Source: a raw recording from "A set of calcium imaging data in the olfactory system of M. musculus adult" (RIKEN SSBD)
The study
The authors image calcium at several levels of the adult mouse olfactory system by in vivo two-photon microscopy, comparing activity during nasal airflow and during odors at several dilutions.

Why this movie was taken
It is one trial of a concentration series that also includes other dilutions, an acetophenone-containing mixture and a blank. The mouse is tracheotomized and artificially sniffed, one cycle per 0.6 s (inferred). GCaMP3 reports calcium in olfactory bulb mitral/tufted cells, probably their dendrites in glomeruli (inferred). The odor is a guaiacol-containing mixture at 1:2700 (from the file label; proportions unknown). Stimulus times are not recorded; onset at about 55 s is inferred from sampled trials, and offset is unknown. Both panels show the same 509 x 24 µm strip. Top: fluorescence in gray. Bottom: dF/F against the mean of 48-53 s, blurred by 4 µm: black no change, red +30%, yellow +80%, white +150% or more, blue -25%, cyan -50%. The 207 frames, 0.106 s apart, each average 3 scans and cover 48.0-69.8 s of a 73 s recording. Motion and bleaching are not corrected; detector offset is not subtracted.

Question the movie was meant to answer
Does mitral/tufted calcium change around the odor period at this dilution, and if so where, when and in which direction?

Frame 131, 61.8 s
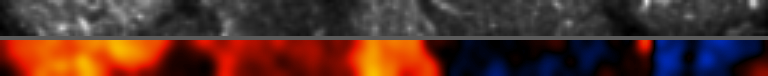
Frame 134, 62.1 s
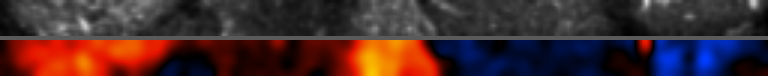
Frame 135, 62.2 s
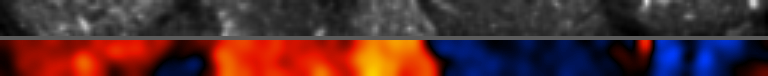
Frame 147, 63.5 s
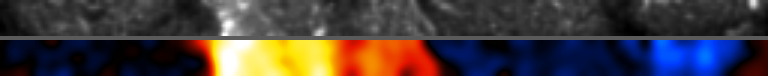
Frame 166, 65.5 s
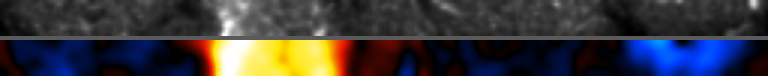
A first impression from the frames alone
One glomerulus goes from odor excitation to a lasting dip and loses its airflow rhythm. Frames: this patch is excited to about +70% early in the odor, falls below its mean from 61.7 s and stays near -22% to 69.8 s, almost flat across sniffs. The near-end patch keeps its own rhythm, and by the notes the blank trial shows neither the depth nor the loss of rhythm here. Losing the mean level and the modulation together suggests that the airflow-driven part of the baseline has been removed, rather than that a constant has been subtracted. Inference: adapted or desensitised sensory neurons could stop reporting airflow, or presynaptic inhibition could gate it. This would be cross-adaptation between an odor and mechanical drive within one receptor channel.

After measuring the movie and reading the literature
After an odor, some glomeruli stop following airflow
After about six seconds of odor, one spot in a mouse's smell center fell below its resting level and nearly stopped pulsing with each artificial sniff in all three trials of one odor mixture, but not with another mixture or with no odor.

In this mouse air is drawn through the nose every 0.6 s, and glomeruli pulse with it without added odor. What becomes of that pulse after an odor? No sensory axon, glutamate or airflow recording exists here, so the cause cannot be tested; the effect can.

In the main movie the far patch is excited from 55 s, follows each sniff to about 61 s, then falls below its starting level. The reader's figures fit the displayed panel (+0.73, then -0.222); the gray panel gives -0.40, so depth depends on unknown offsets. Rhythm drops to 13%, and six sub-regions agree at 0.09-0.20. A trace remains and grows a little by the end.

The loss repeats in this patch in 3 of 3 guaiacol-mixture trials (0.32, 0.13, 0.30), and is absent with the acetophenone mixture (1.15) and the blank (0.90). Across patches it is below 0.35 in 6 of 20 odor patch-trials, all in the far and third patches, and in 0 of 5 blank patch-trials. All come from one mouse and area, with one trial per condition. So it depends on patch and odor, but is not unique to one glomerulus, and the near patch does not keep its rhythm intact (0.49).

Focus, motion, bleaching, scan averaging and a stopped pump do not explain it.

The reader's step from 'mean and rhythm both lost' to 'airflow drive removed' is only partly supported. Rhythm follows mean level across the 20 odor patch-trials (Spearman 0.72), as an insensitive indicator at low calcium would also give. Against that, far-patch sniff peaks end before the level is low, and the third patch nearly loses its rhythm with mean still at +0.91; adding the pre-odor rhythm back there is detected.

Adapted sensory neurons are my first choice, about 50%; post-odor inhibition is about 30%. For adaptation: suppressed mitral/tufted calcium usually accompanies reduced glutamate (PMC8059884), and mechanical and odor responses share cAMP (PMC7198493). Against it: excitation size does not predict the loss (Spearman 0.33), dilutions are not monotonic, one strongly excited patch gains rhythm, and the far patch followed sniffs to odor end.

The nearest paper opened is PMC8059884. What may be new is the odor-dependent near-loss of the odor-free rhythm in particular glomeruli. The likely source, Iwata et al. 2017, could not be read, so this may already be shown there. I score it as a new case of a known kind.

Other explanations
1. Post-odor inhibition (presynaptic or postsynaptic) or loss of external tufted drive, about 30%. For: starts at odor end; brief silence in several patches. Against: lasts 8 s or more; PMC8059884 found little evidence for inhibition-driven suppression. Not excluded.
2. Constant subtraction plus an insensitive indicator at low calcium, about 15% as whole cause. For: rhythm ratio follows mean level over 20 odor patch-trials (Spearman 0.72, p 0.0003), and the 1:2700 dip sits at a floor. Against: far-patch sniff peaks stop before the level is low; third patch at 1:2700 has amplitude/F0 0.017 while mean is +0.91.
3. Slow calcium clearing masking the third patch: adding the pre-odor rhythm back to its decay is detected (0.0166 and 0.0180 against observed 0.0052 and 0.0051), so masking by the slope alone is unlikely; this add-back is linear and does not test indicator saturation. Also the third patch at 1:300 shows rhythm at raised mean (1.36 early), so loss there is not general.
4. Focus, motion, bleaching, display or pump artefact, under 3%.
5. Valve or flow transient as sole cause, under 5%: the blank has transients at about 55 and 61 s in the near patch, none in the far patch.

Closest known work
Nearest: PMC8059884 (passages opened). Same: mitral/tufted suppression below baseline with reduced glutamate; sensory adaptation proposed. Differs: the passages read do not measure the odor-free sniff rhythm after odor end.
PMC7198493 (passages opened): odors and mechanical puffs act through cAMP; strong or repeated stimulation silences OMP-knockout receptor neurons. Differs: slices, mostly knockouts, no odor-then-airflow test in the passages read.
PMC4585128 (passages opened): habituation and cross-habituation of glomerular odor responses after 30 s of odor, attributed to the periphery. Differs: tests odors, not airflow rhythm.
PMC13116878 (passages opened): basal glomerular activity depends on airflow and sensory spiking. Differs: no post-odor loss in passages read.
PMC7378796 (passages opened): sniff-locking without odor. PMC3610170 (passages opened): habituating sniff-locked responses. Neither shows the loss in the passages read.
Left as new: odor- and glomerulus-dependent near-loss of the odor-free sniff rhythm for seconds after an odor, with the caveat that Iwata 2017 was not read.

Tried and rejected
Rejected: focus or motion (shift at most 0.15 px in the main movie; up to 0.55 px far-region drift at 1:8100); bleaching (blank mean ratio 0.94); stopped pump; ROI choice (six sub-regions agree); display scaling (both panels agree on rhythm loss, differ on depth).
Processing: 3-scan averaging samples at 9.4 Hz, far above 1.67 Hz, and was the same before and after, so it cannot make the loss. The time excerpt ends at 69.8 s, so full recovery cannot be timed. The 24 µm strip samples only part of each glomerulus. Neuropil and offset were not removed; they change depth and ratio of means but not the absolute rhythm amplitude.
Came out negative: excitation size against loss (Spearman 0.33, p 0.16), dose dependence (0.32, 0.13, 0.30), and separation of subtraction from removal by amplitude against mean (Spearman 0.72). One 1:8100 far sub-region has no mean drop (+0.05) although its rhythm ratio is 0.42; a bright structure there drifts. The blank is brighter and shifted by about 12 px, so its plane may differ.

